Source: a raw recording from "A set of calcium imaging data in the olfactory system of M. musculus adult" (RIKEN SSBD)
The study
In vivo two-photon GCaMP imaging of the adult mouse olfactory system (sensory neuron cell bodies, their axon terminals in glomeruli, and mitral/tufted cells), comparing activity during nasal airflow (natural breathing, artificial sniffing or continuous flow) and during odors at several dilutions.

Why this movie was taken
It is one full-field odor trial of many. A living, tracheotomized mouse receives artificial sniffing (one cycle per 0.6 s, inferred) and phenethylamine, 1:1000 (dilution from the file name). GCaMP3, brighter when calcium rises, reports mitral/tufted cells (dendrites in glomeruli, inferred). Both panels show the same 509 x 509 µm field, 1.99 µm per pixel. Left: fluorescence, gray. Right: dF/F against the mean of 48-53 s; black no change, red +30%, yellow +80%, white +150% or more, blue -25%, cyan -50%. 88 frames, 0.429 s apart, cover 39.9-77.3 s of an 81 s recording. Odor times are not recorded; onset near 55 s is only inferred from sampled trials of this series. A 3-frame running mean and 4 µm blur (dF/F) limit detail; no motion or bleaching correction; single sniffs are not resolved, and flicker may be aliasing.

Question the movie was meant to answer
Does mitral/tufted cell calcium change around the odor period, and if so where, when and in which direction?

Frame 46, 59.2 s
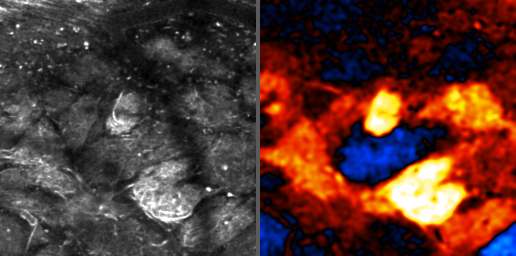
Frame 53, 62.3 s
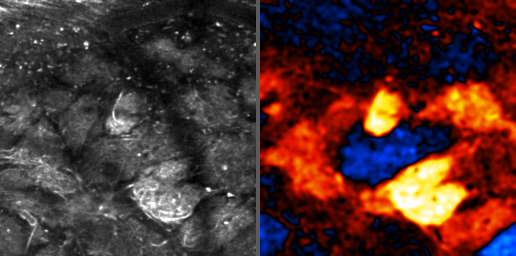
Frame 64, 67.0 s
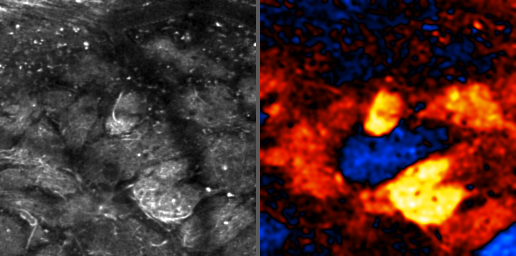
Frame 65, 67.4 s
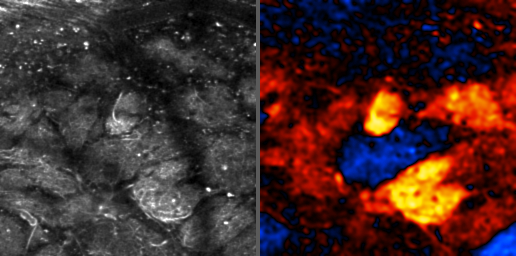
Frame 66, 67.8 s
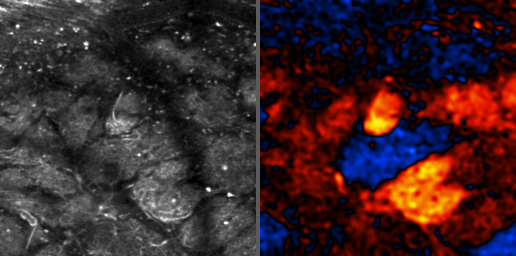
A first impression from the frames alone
One glomerulus reverses sign, from odor suppression to strong late activation. Frames: this glomerulus turns negative about 1 s after odor onset, stays about 10% low past offset, crosses reference near 72.5 s and reaches about 45-75% at 77.3 s. The rise far exceeds the earlier dip. Inference: rebound is possible, but a reversal lagging offset by about 5 s also fits a concentration-dependent sign change, in which lingering dilute odor excites a glomerulus that the full dose suppresses. The last frame averages two scans, so the final jump may be partly sniff phase.

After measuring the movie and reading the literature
Odor-silenced glomerulus lights up seconds after odor ends
In three of three recordings of one mouse brain field, one cluster of smell-relay endings goes quiet while an amine odor lasts, stays quiet about four seconds longer, then grows brighter than before the odor; the cause was not tested.

What could not be tested comes first. There is no stimulus log, blank trial, dilution series or second animal, so the cause of this event is open. What is seen is solid. In 3 of 3 recordings of one field, the lower-left glomerulus dims during odor, remains dim about 4 s after the strongly excited glomeruli switch off, then climbs above its resting level. In the main movie it goes from -10% to +45% over the last three frames; the raw panel agrees. The 60% of the last frame is less reliable, because that frame averages fewer scans. The outline does not move, drift is at most 0.3 px, the core brightens more than the rim and the surround stays within a few percent. A running mean of three frames cannot create a 4 s delay.

The glomerulus also brightens briefly as odor arrives in 2 of 3 movies, core more than rim and ahead of the surround. The main movie does not support this: the increase is small and stronger at the rim, as contamination would give. It precedes the strong glomerulus in only one trial. The late signal carries a ripple near 0.65 Hz in 3 of 3, which simulated noise gives in 0.2% of runs. That suggests inhalation-coupled drive, although the window is short and the phase does not match other glomeruli consistently.

Simple rebound fits poorly: the opposite-corner glomerulus is suppressed at least twice as deeply, yet recovers at once and overshoots by 8-9%, and the trial with least suppression has a late rise at least as large (n = 3).

My preferred reading, at about 40%, is a very sensitive channel silenced by the full dose and excited by the fading remainder. Phenylethylamine drives dorsal TAAR4 and TAAR3 glomeruli at extremely low concentrations (PMC6056506), and sensitive mitral/tufted glomeruli are often non-monotonic with dose (PMC11908152). Against it, two strongly excited glomeruli also fall nearly to reference and rise again in 3 of 3. Decaying odor alone would not do that. Release of shared inhibition, recovery from adaptation, or an unlogged airflow change could; flow-related post-odor responses are known in the lateral bulb (PMC6768483).

The record holds no paper text or figures and searches did not return the presumed paper. Non-monotonic coding and off-responses are known. What I did not find in the passages read is a suppressed glomerulus that stays silent for seconds past offset and then reverses. It is a new case of a known kind, in one glomerulus of one animal.

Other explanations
1. Release of shared inhibition or recovery from adaptation across several glomeruli, driven by airflow or weak residual odor. For: strong, small and BL glomeruli rise together in 3 of 3. Against: BL has the opposite sign during odor and rises as much or more. About 30%; overlaps with the best explanation.
2. Unlogged event after offset (purge, flow or pressure change, second delivery). For: no stimulus log; flow-related post-odor responses exist (PMC6768483). Against: gradual rise over more than 5 s, starting at 71.3-72.1 s; a separate glomerulus at the right edge steps up at 68 s already. About 18%.
3. Intrinsic post-inhibitory rebound. For: suppression comes first. Against: 4 s delay; BR, more suppressed, barely overshoots; trial 4 has the least suppression and a late rise at least as large (n = 3). About 9%.
4. Motion, focus, bleaching, display, neighbour bleed-through. Against: drift at most 0.3 px, raw panel agrees, core brighter than rim, quiet surround, 3 of 3 repeats. About 3%.

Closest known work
Nearest: PMC11908152 (passages opened). Same: M/T glomeruli non-monotonic with dose, more so in sensitive ones, nearly half of glomeruli. Differs: separate concentrations, measured during odor; no post-odor reversal in the passages read. Left as new: a suppressed glomerulus that stays silent about 4 s past offset and then activates.
PMC6056506 (passages opened): TAAR4/TAAR3 dorsal glomeruli extremely sensitive to phenylethylamine. Differs: receptor axons; no silencing or post-odor reactivation in passages read.
PMC6768483 (passages opened): post-odor responses, lateral bulb, low concentration, flow/pressure related. Differs: not seen in dorsal bulb; just after odor removal.
PMC8059884 (passages opened): suppressive M/T signals match suppressed glutamate input; biphasic responses 3.5%. Differs: short odors, no late reversal in passages read.
PMC4219419 (passages opened): mitral cells occasionally show off-responses, tufted cells none detected. Differs: cells.
PMC6397952 (passages opened): M/T cells responding to concentration decrements, single-sniff timescale.
PMC4585128 (passages opened): habituation after 30 s odor is peripheral and lasts minutes.

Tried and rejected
Edge entry or drift: rejected. Bleed-through: rejected for the late rise in 3 of 3; for the onset transient rejected in 2 of 3 and not in the main movie. Duplicate frames: none. Rebound scaling with depth: opposite order across trials, n = 3. Changing floor: BL grey level during odor is 55-57 in all trials while baseline is 58, 66, 70 in trials 4, 5, 6, so differing suppression mostly reflects resting activity; carry-over between trials is speculation. My earlier claim that BL leads the strong glomerulus: kept for trial 6 only. Pre-odor BL ripple at the alias: 2 of 3, main movie peaks at 0.21 Hz. Late phase match with other glomeruli: came out inconsistent. Undoing the 3-frame mean amplifies noise and is not relied on.
Could processing have made it? The running mean blurs timing by about one frame (0.43 s), matters for onset order, and cannot make a 4 s lag; the last frame averages fewer scans and inflates 59.9%; the dF/F blur and reference do not matter because the grey panel agrees; the cut at 77.3 s hides the peak and end.

